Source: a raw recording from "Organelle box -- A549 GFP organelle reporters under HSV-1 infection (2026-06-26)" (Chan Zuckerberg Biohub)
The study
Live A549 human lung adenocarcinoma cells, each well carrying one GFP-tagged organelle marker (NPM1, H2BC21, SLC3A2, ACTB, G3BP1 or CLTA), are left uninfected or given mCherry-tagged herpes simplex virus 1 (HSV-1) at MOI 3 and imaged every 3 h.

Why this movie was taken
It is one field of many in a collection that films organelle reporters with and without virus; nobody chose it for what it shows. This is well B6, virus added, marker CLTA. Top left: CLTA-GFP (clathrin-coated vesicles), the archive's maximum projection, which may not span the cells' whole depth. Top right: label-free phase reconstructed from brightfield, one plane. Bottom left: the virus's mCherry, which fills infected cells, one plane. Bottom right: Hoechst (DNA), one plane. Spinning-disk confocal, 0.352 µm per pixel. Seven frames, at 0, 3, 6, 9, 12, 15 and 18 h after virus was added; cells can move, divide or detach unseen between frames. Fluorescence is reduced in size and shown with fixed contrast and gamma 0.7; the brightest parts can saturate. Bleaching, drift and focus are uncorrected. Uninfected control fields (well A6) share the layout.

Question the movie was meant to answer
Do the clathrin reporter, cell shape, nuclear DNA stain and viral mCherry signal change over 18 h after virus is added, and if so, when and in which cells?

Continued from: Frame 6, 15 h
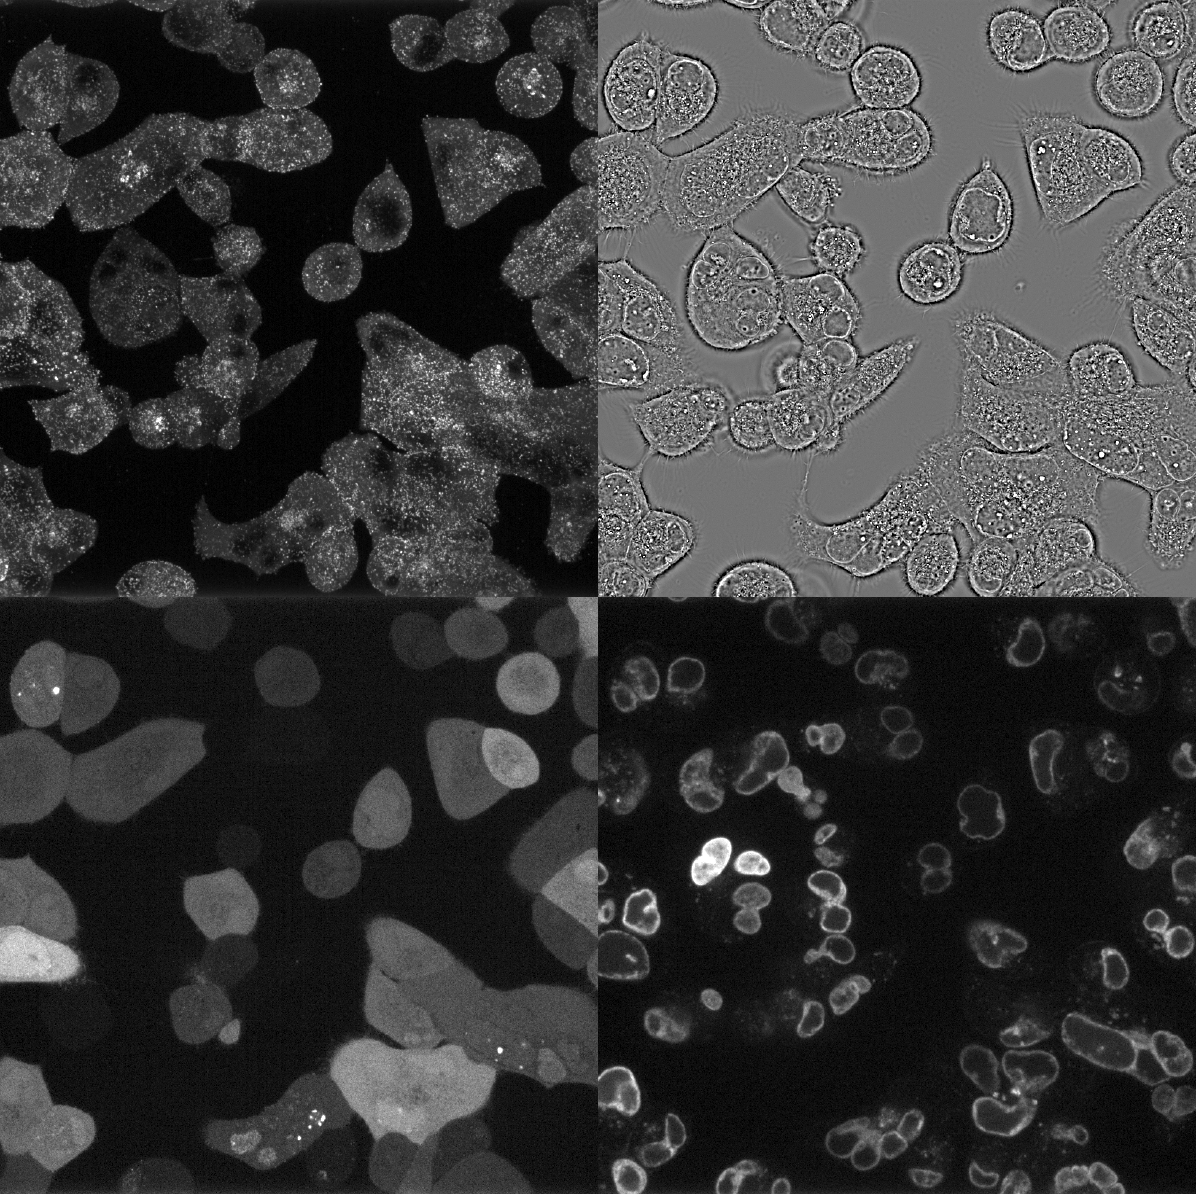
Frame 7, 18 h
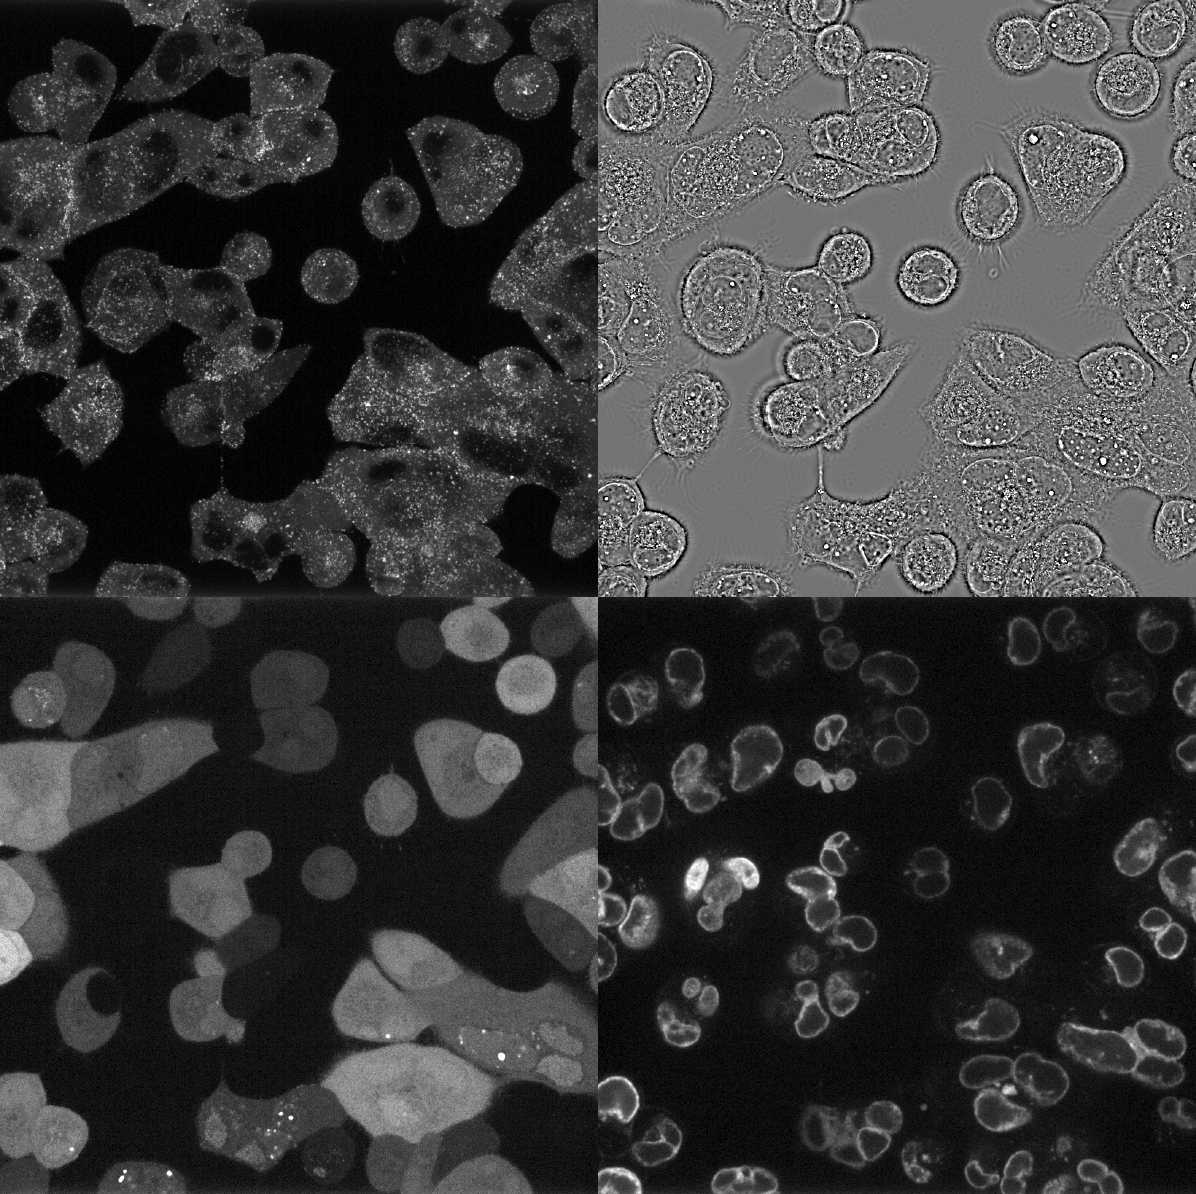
Viral gene expression is still spreading, and cells that were slow at 15 h are catching up. The long cell's left neighbour has about doubled its mCherry, the lower cell of the upper pair has become clearly positive, and a small round cell above the one left of the central pair now nearly matches it, with a rim-like nucleus. In the broad cell at right, mCherry has become higher inside all three hollow nuclei than in the cytoplasm, so the reporter, or something it is fused to, is gathering in the nucleus.

The contracted lower-left cell has also gained mCherry, except in a round inclusion that holds its own small Hoechst bodies. This is probably an mCherry-negative cell inside or overlapping a positive one. In the formerly blebbing cell, still without mCherry, a rounded inner outline again surrounds the dumbbell nucleus between the two bright nuclei, which supports the cell-in-cell reading.

Clathrin puncta persist and now line the long cell's contact with its left neighbour, about twice as bright as the neighbour's cytoplasm, where no such line stood at 15 h. The long cell's own cluster has dispersed, but the upper-right coarse cluster and the multinucleate lower cell's hub remain, so hub loss is not general. Some positive cells are spreading while the teardrop cell has rounded, so cytopathic change remains uneven.

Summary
A549 cells form an adherent sheet in which clathrin coats pits at the plasma membrane and carriers leaving trans-Golgi and endosomal membranes. At 0 h CLTA-GFP marked puncta throughout the cells and juxtanuclear hubs, Hoechst filled most nuclei and mCherry was at background. Cells contracted and gaps opened by 3 h; by 9 h the sheet had broken into islands and rounded cells, with about a quarter of the field bare, and a third from 12 h.

Viral gene expression became detectable in three cells at 6 h, in a dozen or more at 9 h and in most by 12 h, then spread and intensified to 18 h. Nuclei became Hoechst rims with dark interiors: about 3% at 0 h, 16% at 6 h, 44% at 12 h and 73% at 18 h. This fits viral replication compartments displacing host chromatin, as in other work (PMC6832731), though no viral DNA was labelled. Nuclei could hollow before mCherry was visible, so the reporter probably lags behind nuclear infection.

Clathrin kept assembling into puncta. Some hubs dispersed and others persisted to 18 h. Some infected cells flattened again, so shape change was not simply progressive.

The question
Largely yes for mCherry, chromatin and cell shape. mCherry gain runs from 6 to 18 h. Nuclear hollowing appears at 6 h and affects most mCherry-positive nuclei by 12–18 h, while in three uninfected fields it never exceeded about 6% of nuclei. Separation and rounding begin by 3 h, before mCherry. Two other infected fields, one in another well, do the same, whereas uninfected cells stay flat, close their gaps and divide, so these changes go with adding virus. The control wells began sparser and handling was not matched, so direct viral action is likely but not proven, least of all in mCherry-negative cells. Clathrin changes least: puncta persist, hub loss is uneven and rounding confounds it. The brightest nuclei at 18 h belong to an mCherry-negative cell, but they were already among the brightest at 0 h; only their staying filled is informative. Single-cell tracking and density-matched mock wells are still needed; 3 h gaps limit timing.

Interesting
1. Between 6 and 9 h a cell with a dumbbell nucleus comes to lie inside a large binucleate, mCherry-negative cell, whose nuclei bend into crescents at 12 h; both nuclear sets persist to 18 h. A lower-left positive cell surrounds an mCherry-negative inclusion at 18 h. This could be entosis, which lost adhesion favours in other work (PMC12524069). Confidence is moderate because overlap remains possible. Test with 3D membrane imaging, ROCK inhibition and mock counts.

2. mCherry forms bright foci inside hollow nuclei, first in a compact cell at 6 h, then in the lower multinucleate cell (9–18 h) and the broad cell at right (15–18 h), where diffuse mCherry also rises above the cytoplasm in all three nuclei by 18 h. This could mean viral assembly sites, or aggregated tagged protein, as some tagged VP26 capsid proteins form (PMC3432071); the tag's position is not stated. Confidence is high for the nuclear position, low for the cause. Test with ICP8 and VP5 staining and the virus's construct map.

3. CLTA puncta line the contact between the long upper-left cell and its left neighbour at 18 h, but not at 15 h, as both express mCherry. Clathrin-dependent sorting might be sending viral glycoproteins to junctions for spread, but overlapping membranes could look similar. Confidence is low. Test with gE staining, gE-null virus and confocal sections.

